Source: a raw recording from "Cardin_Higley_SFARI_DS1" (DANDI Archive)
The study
MeCP2 regulates gene expression; its loss causes Rett syndrome and its excess MECP2 duplication syndrome. The authors compare large-scale neocortical activity in awake, head-fixed control, MeCP2 knock-down and MeCP2 overexpression mice (CRISPR).

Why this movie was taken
It is one recording of many, not chosen for what it shows. Female mouse 407, overexpression group; no stimulus listed. Dorsal neocortex, both hemispheres from above, possibly rotated or mirrored. GCaMP brightens with pooled activity of many cells per pixel; the authors corrected for blood flow. Left: fluorescence, fixed contrast, gamma 0.7. Right: dF/F against each pixel's mean in this clip, -2.8% (black) to +3.9% (white), smoothed, with dim and noisy pixels damped. Midline and rear-vein changes are likely residual blood signal; mottling is noise. 200 frames, 0 to 59.7 s, each averaging 3 raw frames taken at 10 Hz; every 4th image line used, then enlarged. No motion or bleaching correction was added. Scale not recorded. Wheel speed (2 s means) is mostly 11-34 cm/s, near zero at 28-30 s and 56-60 s; face movement is 28-40 on a 0-100 session scale.

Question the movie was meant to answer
How does activity across the dorsal cortex vary over this minute, and does it relate to running or face movement?

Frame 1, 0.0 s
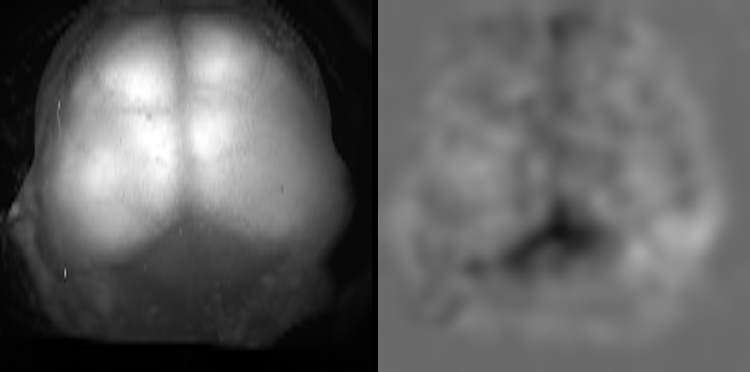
The dorsal neocortex of an awake, head-fixed mouse is seen through both hemispheres, from frontal motor areas through somatosensory and retrosplenial cortex to visual areas at the back. Its excitatory and inhibitory neurons are linked by local, callosal and thalamic loops, so areas often rise and fall together. In other mouse work, running and facial movement accompany neuromodulator release, including acetylcholine and noradrenaline, which shifts cortical activity broadly. GCaMP reports the pooled calcium of many cell bodies and processes at each point. This animal overexpresses MeCP2, a chromatin protein whose dose affects synaptic and excitability genes; one mouse cannot show what that does, but the minute can show how its cortical activity follows behaviour, including two pauses in running.

At the start the cortex is close to its own average for the clip, with only weak, patchy departures and no coordinated wave across the hemispheres. The posterolateral edge of one hemisphere is modestly above its mean without an equal partner opposite, perhaps local activity or an edge effect. The strong dip follows the venous sinuses where they meet behind the cortex, so it probably reflects blood rather than silenced neurons. The uneven raw brightness likely reflects indicator level and optics as well as resting calcium.

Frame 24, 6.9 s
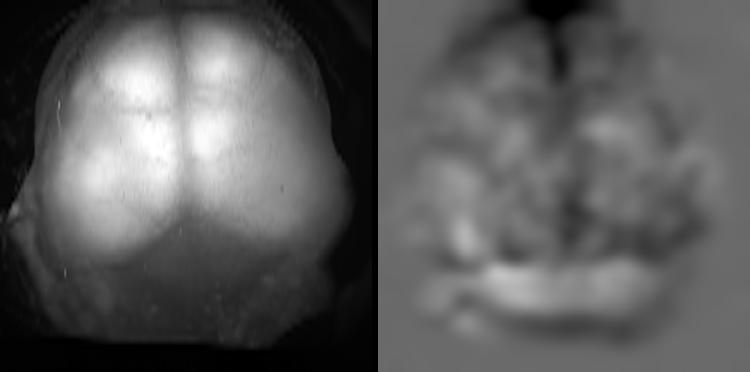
Medial, then lateral cortex becomes more active in both hemispheres while the mouse runs. A weak rise near the midline, over probable retrosplenial cortex, appears by 1.2 s, is strongest at 2.7 s and fades by 3.3 s. By 3.6 s it gives way to lateral patches on both sides, which peak at about 4.2 s and are more focal in one hemisphere, where the patch also outlasts its partner at 4.5 s. They probably lie where somatosensory cortex borders visual and association areas. Callosal links or shared thalamic and arousal input could recruit the two sides together; whisking or visual flow is also possible, since wheel speed (24 to 31 cm/s) and face movement (30 to 33) both edge up, but two-second averages cannot link them. The opposite partner makes local activity likelier than a pure edge effect.

The later changes are less clearly neural. The venous confluence flips from near its mean to far above it at 5.7 s, pointing to blood. By 6.9 s the frontal margin is dark and a bright band lies behind the cortex, mostly outside it, which suggests brain movement or pressure-driven venous change rather than frontal silencing.

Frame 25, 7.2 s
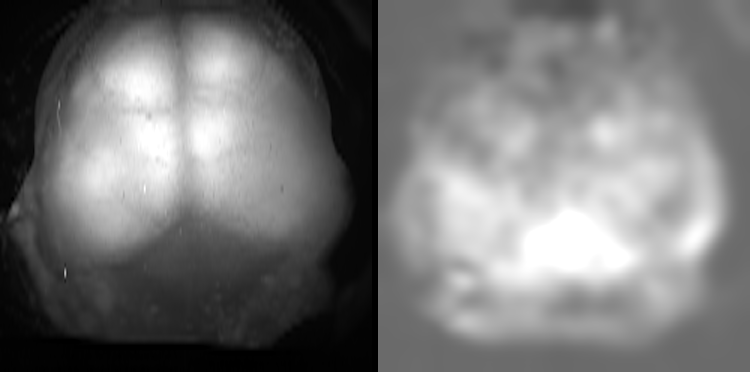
Much of the posterior and lateral cortex rises above its mean in both hemispheres within 0.3 s, while the frontal margin loses most of its dark deficit. GCaMP can rise this fast when many neurons fire together, so a shared thalamic, callosal or arousal-related drive could be recruiting both sides. Paired spots beside the midline, faint at 6.9 s and now stronger, fit this best; they may lie in medial sensorimotor cortex, where limb and trunk signals could arrive during running.

The strongest change is probably not neuronal. It saturates over the venous confluence and spreads onto adjoining posterior cortex, while the band behind the cortex fades at its centre. That suggests a shift in venous blood or brain position, which could also contribute to the bright lateral rims and the frontal recovery. The quick frontal reversal supports the earlier reading that those neurons had not been silenced. The mouse has slowed, from a mean of 31 cm/s over 4-6 s to 15 cm/s over 6-8 s, so a change of pace or posture may accompany the event; face movement hardly changes.

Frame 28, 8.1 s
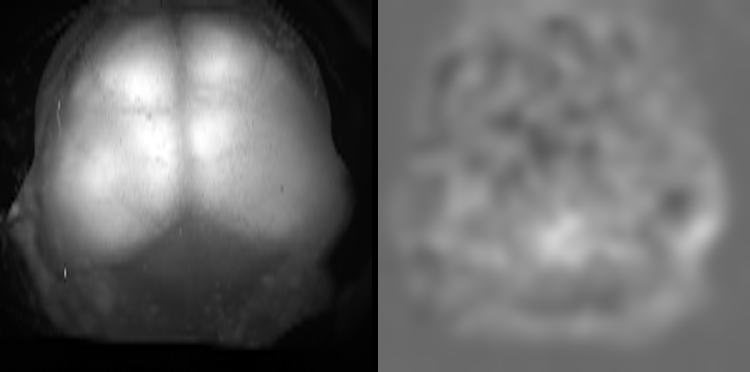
The cortex completes a brief, nearly global rise and returns close to its own average within about a second. At 7.5 s the increase reaches the frontal areas of both hemispheres, which overshoot their mean, while the whole cortex peaks at about 2.6%. Roughly two-thirds of that remains at 7.8 s, and by 8.1 s medial sensorimotor and frontal cortex are back near average, while posterior cortex is still about 1% above it.

A synchronous volley through thalamocortical and callosal loops, ending as firing stops and calcium is cleared, could produce this. The one-sided medial spot that persists through 7.5 s and then fades with the rest fits a local sensorimotor contribution. However, the venous confluence and tissue behind the cortex rise and fall on nearly the same schedule, so residual blood signal or brain movement probably supplies part of the amplitude. A persisting lateral bright rim beside a dark spot also looks more like a vessel or edge shift than neurons being inhibited.

The mouse runs throughout, though slowly (15 cm/s on average over 6-8 s), so ongoing running alone does not explain so short an event.

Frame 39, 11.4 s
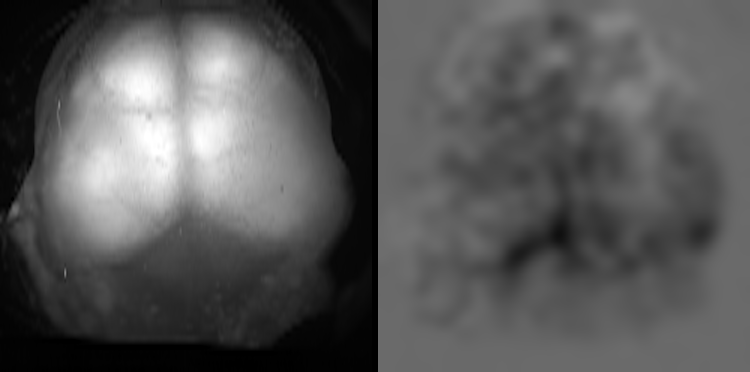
The cortex goes through a second near-global rise about two seconds after the first, then falls below its average. Medial and posterior areas dip at 8.7 s. At 9.0 s a medial sensorimotor patch in one hemisphere leads, and by 9.3-9.6 s both hemispheres are raised, most strongly at the back and only weakly in frontal cortex. The decline is uneven: at 10.2 s posterior cortex of one hemisphere stays active while frontal areas are already near or below their mean. Recurrence suggests a repeatedly recruited thalamocortical or arousal-linked network, but two events do not establish a rhythm. The mouse is still running slowly (18 cm/s over 8-10 s), and two-second wheel averages could hide brief changes in gait.

The venous confluence again saturates, and by 11.4 s the midline and one rear sinus are sharply dark. Blood volume or brain movement therefore probably contributes to both the peak and the trough. A frontolateral patch in one hemisphere remains modestly raised at 11.4 s, possibly local sensorimotor activity, so the low state is not uniform.

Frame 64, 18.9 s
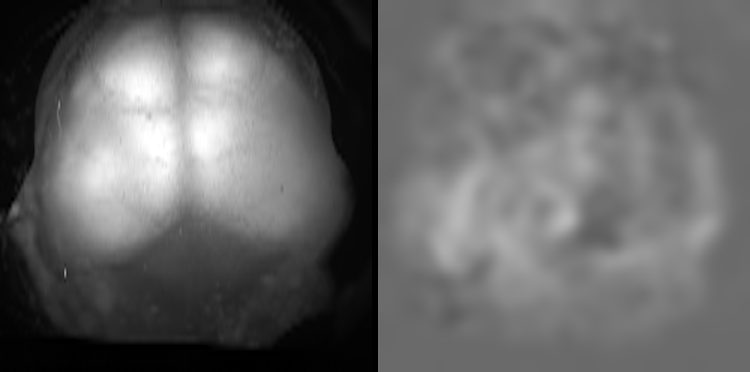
The cortex leaves its low state and then shifts between weak regional patterns, without an equally strong global rise. By 12.6 s both hemispheres are near or slightly above their mean. From 12.9 to 13.8 s medial frontal and sensorimotor areas are modestly active while posterior cortex dips, first in one hemisphere and then in paired patches, and by 15.0 s this has faded.

At 15.6-15.9 s the frontal margin turns dark and a band brightens behind the cortex, as at 6.9 s. The clearest event follows at 16.2-16.5 s, when frontal and lateral sensorimotor cortex rises on both sides, more broadly in one hemisphere, as the venous confluence turns sharply dark. Here cortex and sinus move in opposite directions, unlike during the earlier global rises, so a uniform brightness change cannot explain it. Local sensorimotor firing during running is plausible, though uneven blood correction or brain movement could contribute.

At 17.1 s one focal sensorimotor patch stands out in a single hemisphere, fitting local firing, and it has mostly faded by 17.7 s. At 18.9 s a weak increase is mainly posterior and lateral. Its rim-like bands and adjoining bright and dark spots at the confluence suggest some vessel or brain movement. Continued running accompanies all these patterns, so running alone does not set any one of them.

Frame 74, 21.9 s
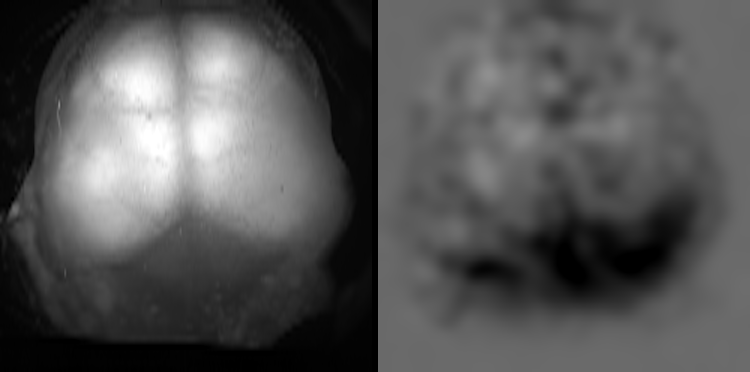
The cortex shows a mild posterior and medial rise in both hemispheres at 19.5 s, weaker than the two earlier global events, then returns to a patchy state near its mean. Shared thalamic or arousal-related drive could produce it, but tissue behind the cortex brightens too, so not all of it need be neuronal.

At 19.8-20.1 s the frontal margin turns sharply dark, with a bright band behind the cortex at first, repeating the 6.9 s pattern. A fast shift of the brain or its venous pressure fits better than frontal silencing, because the deficit is gone by 20.4 s. No comparable global rise follows within two seconds, so this disturbance does not reliably bring one.

Medial sensorimotor cortex is mildly raised on both sides from 20.4 to 21.6 s, more in one hemisphere at first, and is back at its mean by 21.9 s. The rear deficit nearly clears at 20.7-21.0 s, then deepens by 21.9 s along the sinuses and adjoining posterior cortex, further laterally on one side. Blood absorbing light is the likeliest cause, although reduced visual cortical firing cannot be excluded at its edge. The opposed sensorimotor rise argues against a uniform brightness change; the mouse is running.

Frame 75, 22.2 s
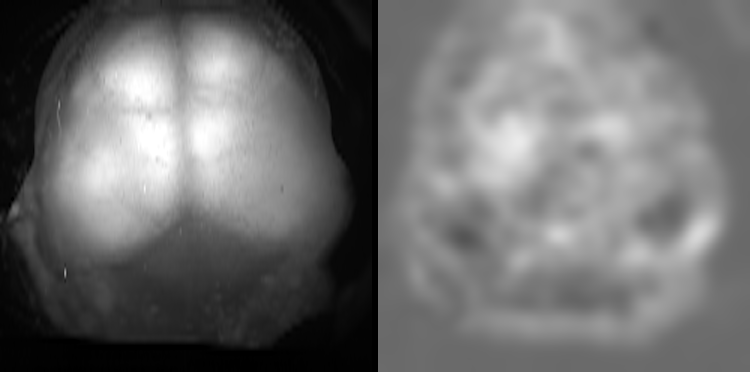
Most of the cortex becomes more active within 0.3 s, jumping to about 1.5% above its mean as the dark rear deficit clears, with medial sensorimotor cortex leading. The most active patch, broader in one hemisphere, probably covers limb or trunk somatosensory cortex and has a smaller partner across the midline. Signals from the running limbs, shared partly through callosal or thalamic links, could produce this lopsided pair; its persistence is not yet known.

Small paired posterolateral spots, probably in visual or association cortex, sit modestly below their mean, resembling the 13.8 s pattern. Activity may be shifting from posterior to sensorimotor networks, but one dip borders a bright rim, so vessel or edge movement may contribute.

The venous confluence moves from well below to about 2% above its mean without saturating. A reversal this fast fits brain movement or a venous pressure change better than slow, activity-driven blood-volume change, and the same cause may enlarge the general brightening. The mouse is running relatively slowly, 16 cm/s on average over 22-24 s.

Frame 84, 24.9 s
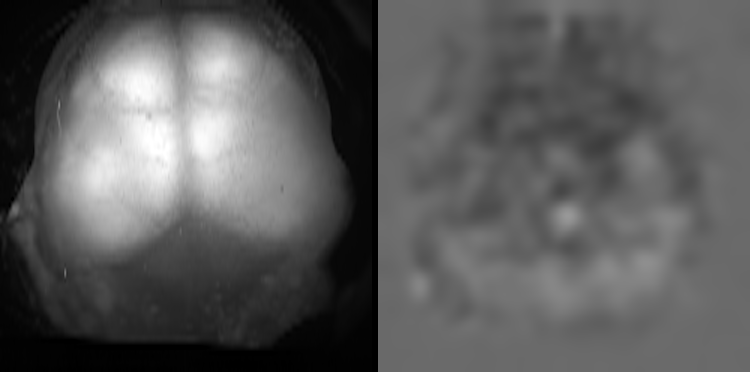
Frontal and medial sensorimotor cortex moves into a low state on both sides, after a broad rise that outlasts the sensorimotor burst of 22.2 s. That lopsided pair blends into the general increase by 22.8 s, as expected of a short burst of firing followed by calcium clearance. The cortex as a whole stays about 1.5% above its mean from 22.2 to 22.8 s, as high as in the 9.6 s rise, so this is a third near-global event. It falls to about 0.9% at 23.1 s and reaches its mean only at 24.0 s. The venous confluence saturates at 22.8 s, so blood or brain movement probably enlarges the rise.

The low state is modest. By 24.6 s it is deepest frontally, while posterior cortex sits slightly above its mean. Unlike the thin dark frontal margins at 6.9 and 19.8 s, this deficit covers broad cortex and persists at 24.9 s, so reduced shared thalamic or arousal-related drive is plausible. Brightening behind the cortex leaves brain movement or blood signal possible.

The mouse is still running, at 25 cm/s over 24-26 s, and the low state begins about four seconds before the listed pause.

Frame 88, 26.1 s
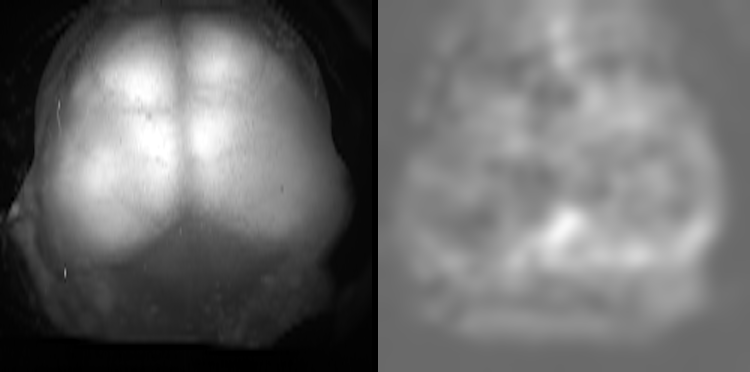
The cortex swings from a widespread low into a fourth broad rise within about a second, still before the listed running pause. At 25.2 s the frontal low has spread over nearly all of both hemispheres, about 1% below their mean. By 25.5 s lateral areas are recovering, while medial cortex, probably retrosplenial, and the venous confluence stay low.

At 25.8 s paired oblique bands in probable sensorimotor cortex rise on both sides, while two spots in medial frontal cortex remain low. The bands lie away from the sinuses and strengthen before the confluence peaks at 26.1 s, so synchronous firing, perhaps shared through callosal or thalamic links, is a better explanation for them than blood signal. A low followed by a rebound would fit neurons recruited again as shared drive returns.

By 26.1 s the increase is nearly general, at about 1.1%, weaker than the earlier three. Its strongest parts, the confluence and one posterolateral rim, probably reflect venous or brain movement, as in the earlier global rises.

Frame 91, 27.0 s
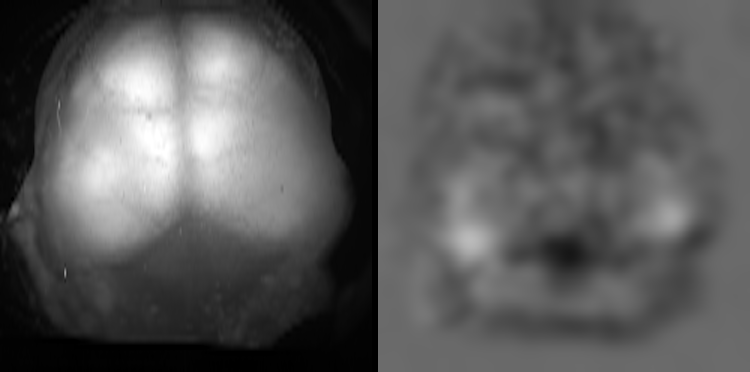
Activity becomes concentrated in paired posterolateral areas, probably visual or neighbouring association cortex, as the fourth broad rise collapses. Most cortex is back near its mean by 26.4 s, and frontal and medial areas are slightly below it by 26.7 s. Weak posterolateral patches are then visible on both sides, and by 27.0 s they have strengthened, each with a fainter extension forward.

The pair builds over at least two frames while the venous confluence turns from bright to sharply dark, so a uniform brightness change cannot explain it. Shared thalamic drive or callosal links could recruit both sides. The pair lies farther back than the focal patch of 3.6-4.5 s, so it is probably a different set of neurons; visual flow during running is a possible but untested source. A dark spot beside one patch and the dark rear margin leave some contribution from brain or vessel movement likely.

The frontal decline could reflect waning shared drive. Mean wheel speed falls from 25 cm/s over 24-26 s to 15 cm/s over 26-28 s, so the mouse is probably already slowing toward its pause.

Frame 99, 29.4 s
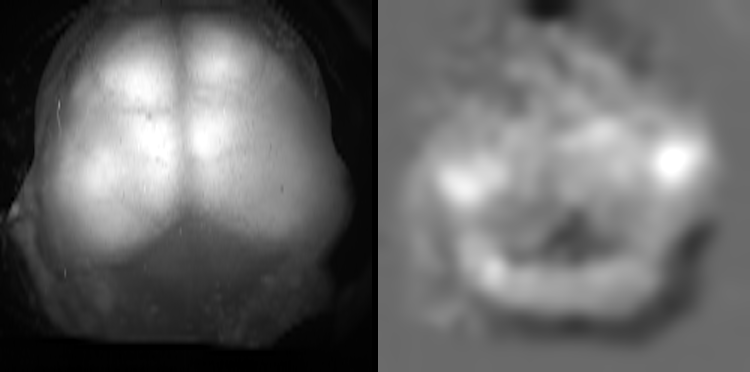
Sensorimotor cortex falls well below its running average around the listed running pause, then activity returns in a different pair of areas. The posterolateral pair persists through a mild general rise at 27.3 s. By 27.9 s both hemispheres are declining, and at 28.2 s the low is deepest, within cortex, in medial sensorimotor areas on both sides, probably limb and trunk. Loss of limb feedback and of running-linked arousal as the mouse stops could explain this; in other mice cortex also dipped below rest when a motorized treadmill stopped, though not when mice stopped by themselves (PMC10120783). The low persists at 28.8 s but is nearly gone by 29.1 s, although the wheel averages near zero until 30 s, so stillness alone does not hold cortex down.

By 29.4 s lateral patches strengthen on both sides, forward of the earlier pair, probably in whisker somatosensory cortex. One lies at the same site as the focal patch of 3.6-4.5 s. The confluence stays below its mean, arguing against a uniform blood-related rise. Face movement averages 34, slightly raised, so whisking is possible but untested.

The dark frontal margin and bright rear band last from 27.9 to 29.4 s, longer than before, and the confluence goes fully dark. This suggests the brain or its venous blood shifted as posture changed, which may exaggerate the low, especially beside the sinuses.

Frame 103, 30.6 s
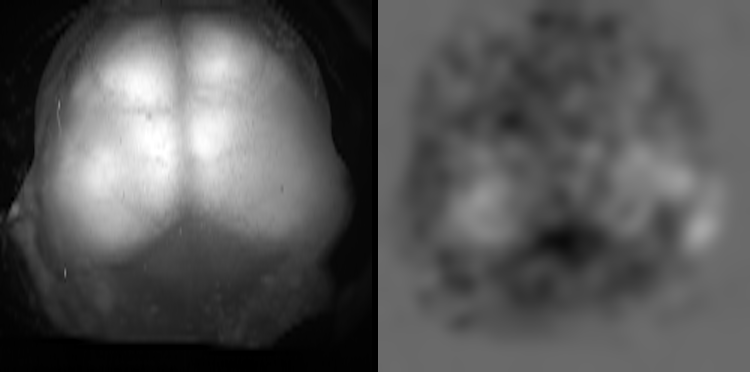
The cortex produces a fifth broad rise as the listed running pause ends, then drops into a frontal and medial low within a second. The lateral pair active at 29.4 s comes first. By 29.7 s most of both hemispheres has joined, more strongly posteriorly and in one hemisphere, to about 2.3% above the mean, and by 30.0 s the rise is weaker. In other mice cholinergic and noradrenergic axons become more active before walking starts, along with whisking (PMC10238096), so arousal-related drive may contribute here. Wheel speed rises from near zero to 30 cm/s and face movement to 40, its highest in the clip, in the next two-second window, which fits preparation to run, although these averages cannot order the events. Similar rises occurred during slow running.

The venous confluence flips from dark to saturated and back to dark by 30.3 s, while the dark frontal margin clears. A brain shift as the mouse changes posture probably inflates the peak.

By 30.6 s weaker lateral to posterolateral patches remain on both sides, slightly farther back in one hemisphere. Their persistence through the rise and fall favours sustained local firing, probably in somatosensory or neighbouring association cortex. The rim spot beside a dark patch may be an edge shift.

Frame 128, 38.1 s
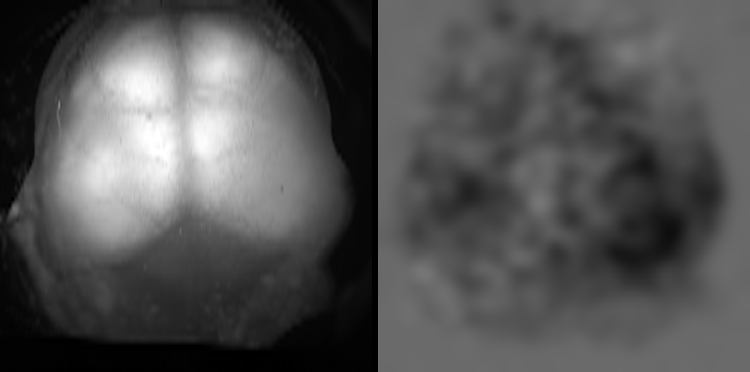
Posterolateral cortex goes from relatively active to relatively quiet on both sides, with a broad cortical low between. The paired patches persist weakly at 31.8 s. By 33.0 s activity forms posterolateral arcs joined by medial, probably retrosplenial, cortex, while frontolateral cortex of one hemisphere dips. Sustained visual or association drive is plausible.

From 33.3 s both hemispheres sink, and from 34.2 to 35.1 s nearly the whole cortex lies about 1.0-1.6% below its mean; small posterolateral patches are spared at first but not at 35.1 s. The mouse slows here to 11 cm/s on average over 34-36 s, with face movement also low at 29, so reduced limb feedback or arousal remains a possible cause, although the decline begins before that window. The bright rear band, dark frontal margin, dark outer edge and a rim spot that flips from bright to black point to brain movement or venous change, which probably exaggerates any drop in firing. Cortex recovers only partly, to 0.6% below its mean at 35.7 s, and stays below it, so a slow decline, neural or from indicator bleaching, may underlie the faster swings.

By 38.1 s posterolateral areas are low on both sides, more broadly in one hemisphere, while probable retrosplenial cortex and the venous confluence are closer to their means. This regional pattern fits waning local or thalamic drive better than a sinus-centred blood change, though uneven blood correction remains possible.

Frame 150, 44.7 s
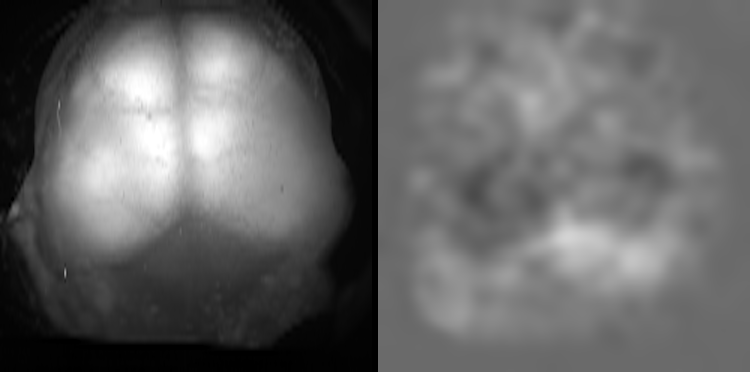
Lateral and posterolateral cortex, probably somatosensory, visual and neighbouring association areas, returns to a low state that builds over about two seconds and clears over about another second. A mild general rise at 39.3 s first interrupts the low of 38.1-38.7 s. By 40.2 s frontal and medial cortex is below its mean while a posterior band stays relatively active. From 41.4 s the low shifts laterally and backward, and by 43.5 s it is deep on both sides, now slightly deeper in the hemisphere opposite the one favoured at 38.1 s.

Waning shared thalamic drive could quiet these paired areas, but the midline darkens with them and the venous confluence falls about 2% below its mean at 43.2-43.5 s. Incompletely corrected blood signal therefore probably contributes. The fade is regional: at 44.1 s medial and frontal cortex is near its mean while a focal pair, at the lateral sites active at 29.4 s and probably in whisker somatosensory cortex, is still about 2% low. That outlasting pair is the better evidence for reduced local firing.

By 44.7 s frontal cortex is slightly raised and the pair has nearly recovered. The bright confluence and adjoining posterior margin are probably vascular or movement-related. The mouse keeps running, at 30 cm/s over 42-44 s, so stopping cannot explain this low.

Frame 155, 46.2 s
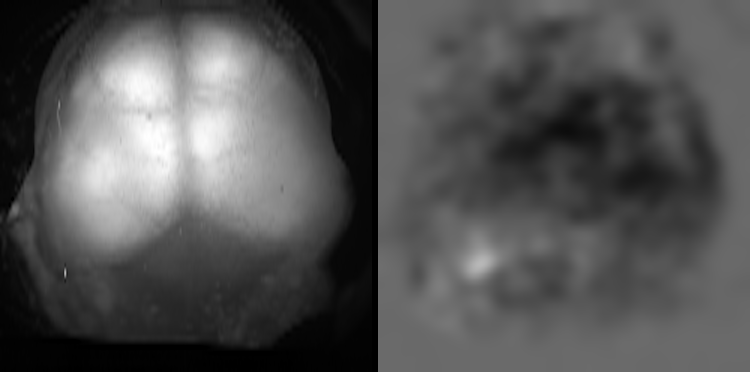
The cortex enters another low state, but this one starts in one hemisphere and spreads to the other in under a second. At 45.0 s the two hemispheres are equally raised, by about 0.4%, and posterior cortex is brighter still. At 45.6 s lateral and posterolateral cortex dips on one side, while the opposite hemisphere is still slightly above its mean. By 45.9 s the dip is deep and reaches the midline, and by 46.2 s it is strongest in medial sensorimotor cortex, extending into the opposite hemisphere and frontal areas, so the second side trails by roughly one frame, 0.3 s.

Firing may wane locally first and then more widely as callosal or shared thalamic drive falls. The venous confluence drops from well above its mean at 45.3 s to near it at 45.9 s, so blood may contribute, but it never turns dark and its midline position cannot explain a one-sided start. A slight roll of the brain could also darken one side first; the persistent bright spot on the opposite rear margin, beside a dark patch, hints at such movement. No running pause is listed here.

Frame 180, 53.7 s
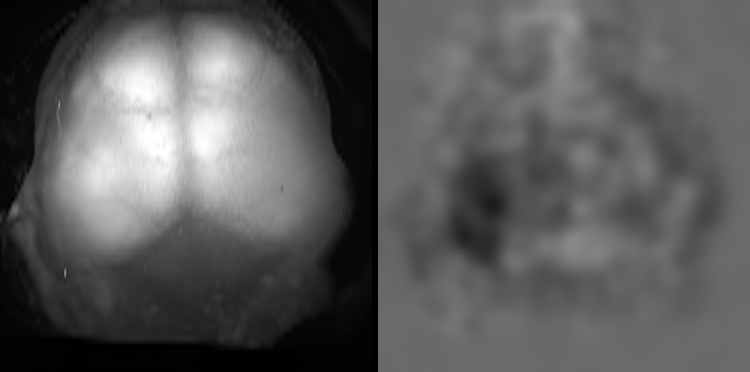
The low state passes to the hemisphere it reached last, then gives way to an opposition between active frontal and quiet posterior cortex. By 47.7 s medial sensorimotor cortex has recovered, but a lateral, probably somatosensory, patch opposite the low's starting side is about 2% depressed. It persists to 48.6 s with only a weaker partner across the midline, fitting locally reduced firing or unevenly corrected blood signal.

A shallow low covers most of both hemispheres at 49.8 s. At 51.0 s a posterior crescent brightens briefly, but it spans the confluence and tissue behind the cortex and is mostly gone by 51.3 s, so blood or movement may explain much of it. From 51.9 s frontal and sensorimotor cortex rises on both sides, and at 52.5 s posterolateral, probably visual, areas drop, more deeply on one side. The confluence stays near its mean, so a shift in thalamic or arousal-related drive between networks is plausible, although a slight brain tilt could add to it, as the dark rear margin suggests.

By 53.7 s the frontal rise has shrunk to a weak medial band, but the one-sided posterolateral low remains. The mouse is still running, so stopping cannot explain it.

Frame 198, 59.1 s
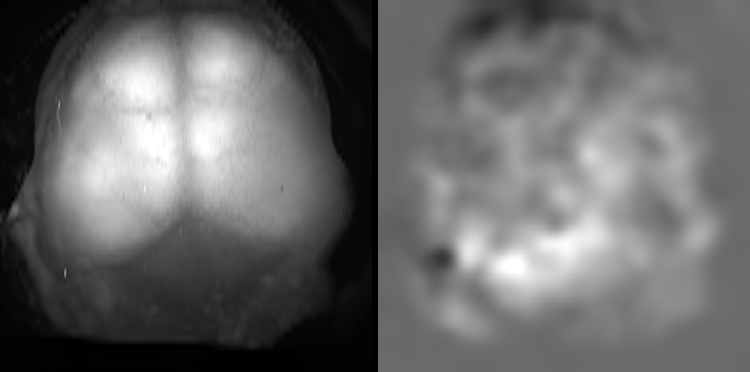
The cortex swings through two lows around the second listed running pause, then rises broadly while the wheel is nearly still. The one-sided posterolateral low weakens at 54.6 s but returns at 54.9 s. At 55.5-56.1 s most cortex is depressed, by up to 1.5%, deepest in posterolateral areas of the opposite hemisphere. Waning arousal or thalamic drive as the mouse slows could explain this, but the two-second wheel averages cannot order them.

After a brief return near its mean at 56.4 s, the cortex falls again, and at 57.6 s medial sensorimotor cortex drops about 2% on both sides, more deeply in one hemisphere, with a dark frontal margin. This repeats the medial sensorimotor low of the first pause, so lost limb feedback or running-linked arousal gains some support, although two pauses with the same margin change cannot separate it from brain movement. Again the low has largely lifted within a second.

At 59.1 s both hemispheres are raised, with a medial parietal or sensorimotor patch stronger on one side, so sustained running is not required for a broad rise. The brightest band, however, follows the confluence and adjoining posterior margin. A dark rim spot on one side at 57.3 s but the other at 59.1 s suggests that brain movement or venous change inflates these swings.

